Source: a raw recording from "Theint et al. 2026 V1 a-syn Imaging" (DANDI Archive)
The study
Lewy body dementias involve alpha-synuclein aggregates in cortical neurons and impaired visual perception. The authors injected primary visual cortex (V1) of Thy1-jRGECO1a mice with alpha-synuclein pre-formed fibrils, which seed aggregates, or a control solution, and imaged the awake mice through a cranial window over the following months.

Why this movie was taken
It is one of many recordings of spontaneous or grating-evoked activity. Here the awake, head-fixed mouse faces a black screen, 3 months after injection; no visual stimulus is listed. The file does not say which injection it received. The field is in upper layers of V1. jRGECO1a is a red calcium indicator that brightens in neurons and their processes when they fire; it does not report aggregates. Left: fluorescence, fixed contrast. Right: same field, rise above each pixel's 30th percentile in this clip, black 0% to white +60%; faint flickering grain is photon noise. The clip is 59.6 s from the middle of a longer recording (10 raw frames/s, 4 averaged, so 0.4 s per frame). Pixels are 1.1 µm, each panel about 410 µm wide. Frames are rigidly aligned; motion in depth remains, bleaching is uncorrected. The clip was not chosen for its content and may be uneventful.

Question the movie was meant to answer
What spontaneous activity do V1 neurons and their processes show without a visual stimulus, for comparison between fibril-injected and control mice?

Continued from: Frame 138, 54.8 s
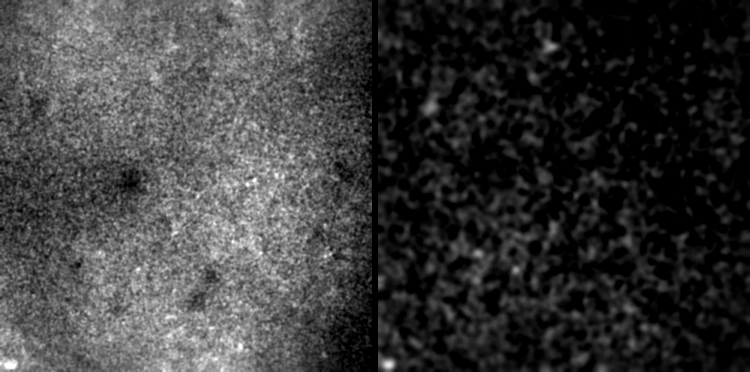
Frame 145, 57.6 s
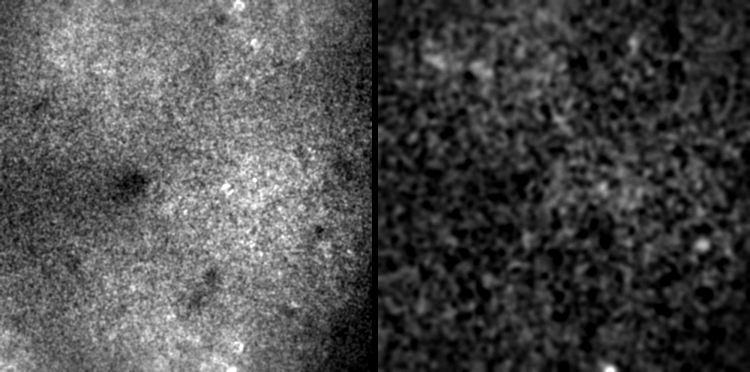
Firing passes among separate neurons or thick dendrites while the neuropil slowly recovers from its lull. The lower-left corner source is lost by 55.2 s. Two sources in the upper right flare at 55.6 s, the upper one being the small ring-shaped top-edge soma active at 8.8-9.6, 35.2 and 38.0 s; they are nearly gone by 56.0 s, and a different one about 20 µm from the lower of these is raised from 56.8 s. The lower-middle source also fires again at 56.0-56.8 s.

The clearest transient belongs to the source just below the small right-hand gap. It is weakly raised at 56.0 s, about doubles its fluorescence at 56.4 s, and fades stepwise to about half of that rise at 57.6 s. The sensor alone would decay much faster, so spiking probably tapers off over more than a second. The same site was active at 9.2, 28.0 and 52.0 s, which supports one neuron or process firing repeatedly there; it lies about 20 µm from the spot active at 32.8 and 44.0 s.

By 57.6 s the neuropil is about 8% above baseline, mainly in the upper left and right of centre, while a bottom-edge source, raised since 57.2 s, is strong. Local synaptic drive could explain the patches.

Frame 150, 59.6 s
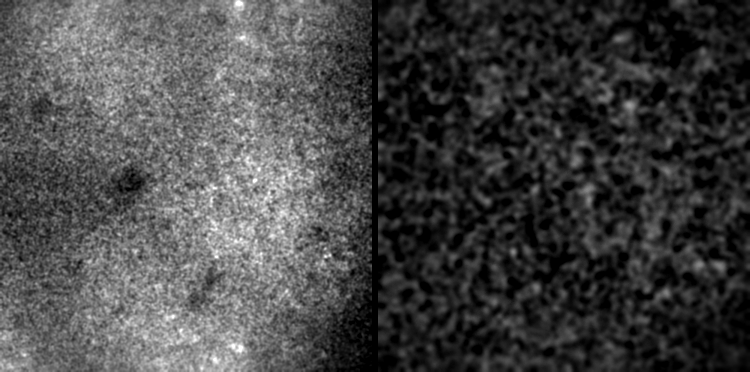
Neurons or thick dendrites keep firing in brief turns over a neuropil that stays moderately raised to the end of the clip. The bottom-edge source is lost by 58.0 s, when an elongated structure roughly 30 µm long, near the centre, brightens for one frame; it may be a short stretch of dendrite or two adjacent processes. The source below the small right-hand gap holds at 58.0 s and is gone by 58.4 s, so its firing probably stops there.

At 58.8 s a compact source near the bottom flares, where one fired at 18.8, 20.4 and 26.8 s, with weaker ones in the lower half and at the right edge. The bottom source is dimmer at 59.2 s and lost by 59.6 s, consistent with calcium clearance after a burst. Neuropil right of centre rises locally at 59.2 s. The shared signal remains 5-7% above baseline from 58.0 through 59.6 s, part of the longest continuous elevation of the clip, which began at 56.8 s. Sparse, staggered local firing therefore continues on top of weak but sustained shared drive, rather than giving way to a lull.

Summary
Excitatory V1 neurons admit calcium when they spike, and jRGECO1a brightens; in Thy1-jRGECO1a lines the signal halves in about 110-180 ms (PMC6181368), so brief bursts fade within a frame or two. Without a stimulus, recurrent circuits, thalamus and arousal signals must drive the cells. Small somata or thick dendrites fired in brief, staggered turns, mostly lasting one to three frames: on the right at 0-0.8 s, left of centre at 7.6 s, at the bottom edge at 22.0 s, upper left at 34.4 s, lower left at 54.4-54.8 s. One bottom-edge source outlasted the rest, active from 43.6 to 46.8 s apart from a one-frame dip.

Around them the neuropil, a mesh of fine dendrites and axons, rose together at 2.0, 21.2, 22.8, 40.0, 43.2 and 46.8 s. The largest rise was about 19% at 43.2 s, and the lowest moments were near 4.8, 24.8, 36.0, 39.2 and 50.4 s. Most rises lasted under a second, as brief shared synaptic input would predict. Vessel-like gaps and steady structures changed no more than photon noise allows, so no focus shift was detectable. The clip ended with neuropil moderately raised, about 6% above baseline; no change persisted across it.

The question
This movie answers the question partly. It shows sparse, staggered local transients, best supported where a source rose or held against the neuropil trend: the lower source at 40.0-40.8 s, a different bottom-edge source at 43.6-46.8 s, the source below the centre at 47.2 s, and the right-hand source that peaked at 56.4 s and ended by 58.4 s. It also shows brief shared neuropil events, correlated across the field but uneven, as at 21.2 s (strongest in the lower left) and 42.8 s (upper half first). A small depth shift through uniform neuropil cannot be fully excluded as a contributor. The movie cannot compare fibril-injected with control mice: it shows one animal of unknown treatment, and the sensor does not report aggregates.

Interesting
1. Some sites reactivated. The small ring-shaped soma at the top edge rose at 1.6, 8.8, 35.2, 38.0 and 55.6 s; the lower-middle source at 9.6, 16.8, 29.2, 35.2, 38.4 and 56.0 s; the site below the small right-hand gap at 9.2, 28.0, 52.0 and 56.4 s. A few neurons may carry much of the spontaneous activity. Confidence is fairly high that the sites repeat, lower that each is one cell. Longer recordings with event rates per cell would test it.

2. Local firing and neuropil often separated. The bottom-edge source stayed high while the neuropil drained at 44.0 s, and the neuropil rose at 40.0 s without strong compact sources. Neuropil may reflect inputs from elsewhere more than local output. Confidence is low to moderate; co-imaging a calcium-independent fluorophore and labelling axons separately would test it.

3. Shared rises were fast on and fast off. The neuropil jumped by 12% between 20.8 and 21.2 s and lost most of that by 21.6 s, yet stayed raised from 56.8 s to the end. Brief volleys of common input and a slower arousal-like state may both act. Confidence is low, because neither movement nor arousal was recorded. Running and pupil recordings with faster, volumetric imaging would separate these.

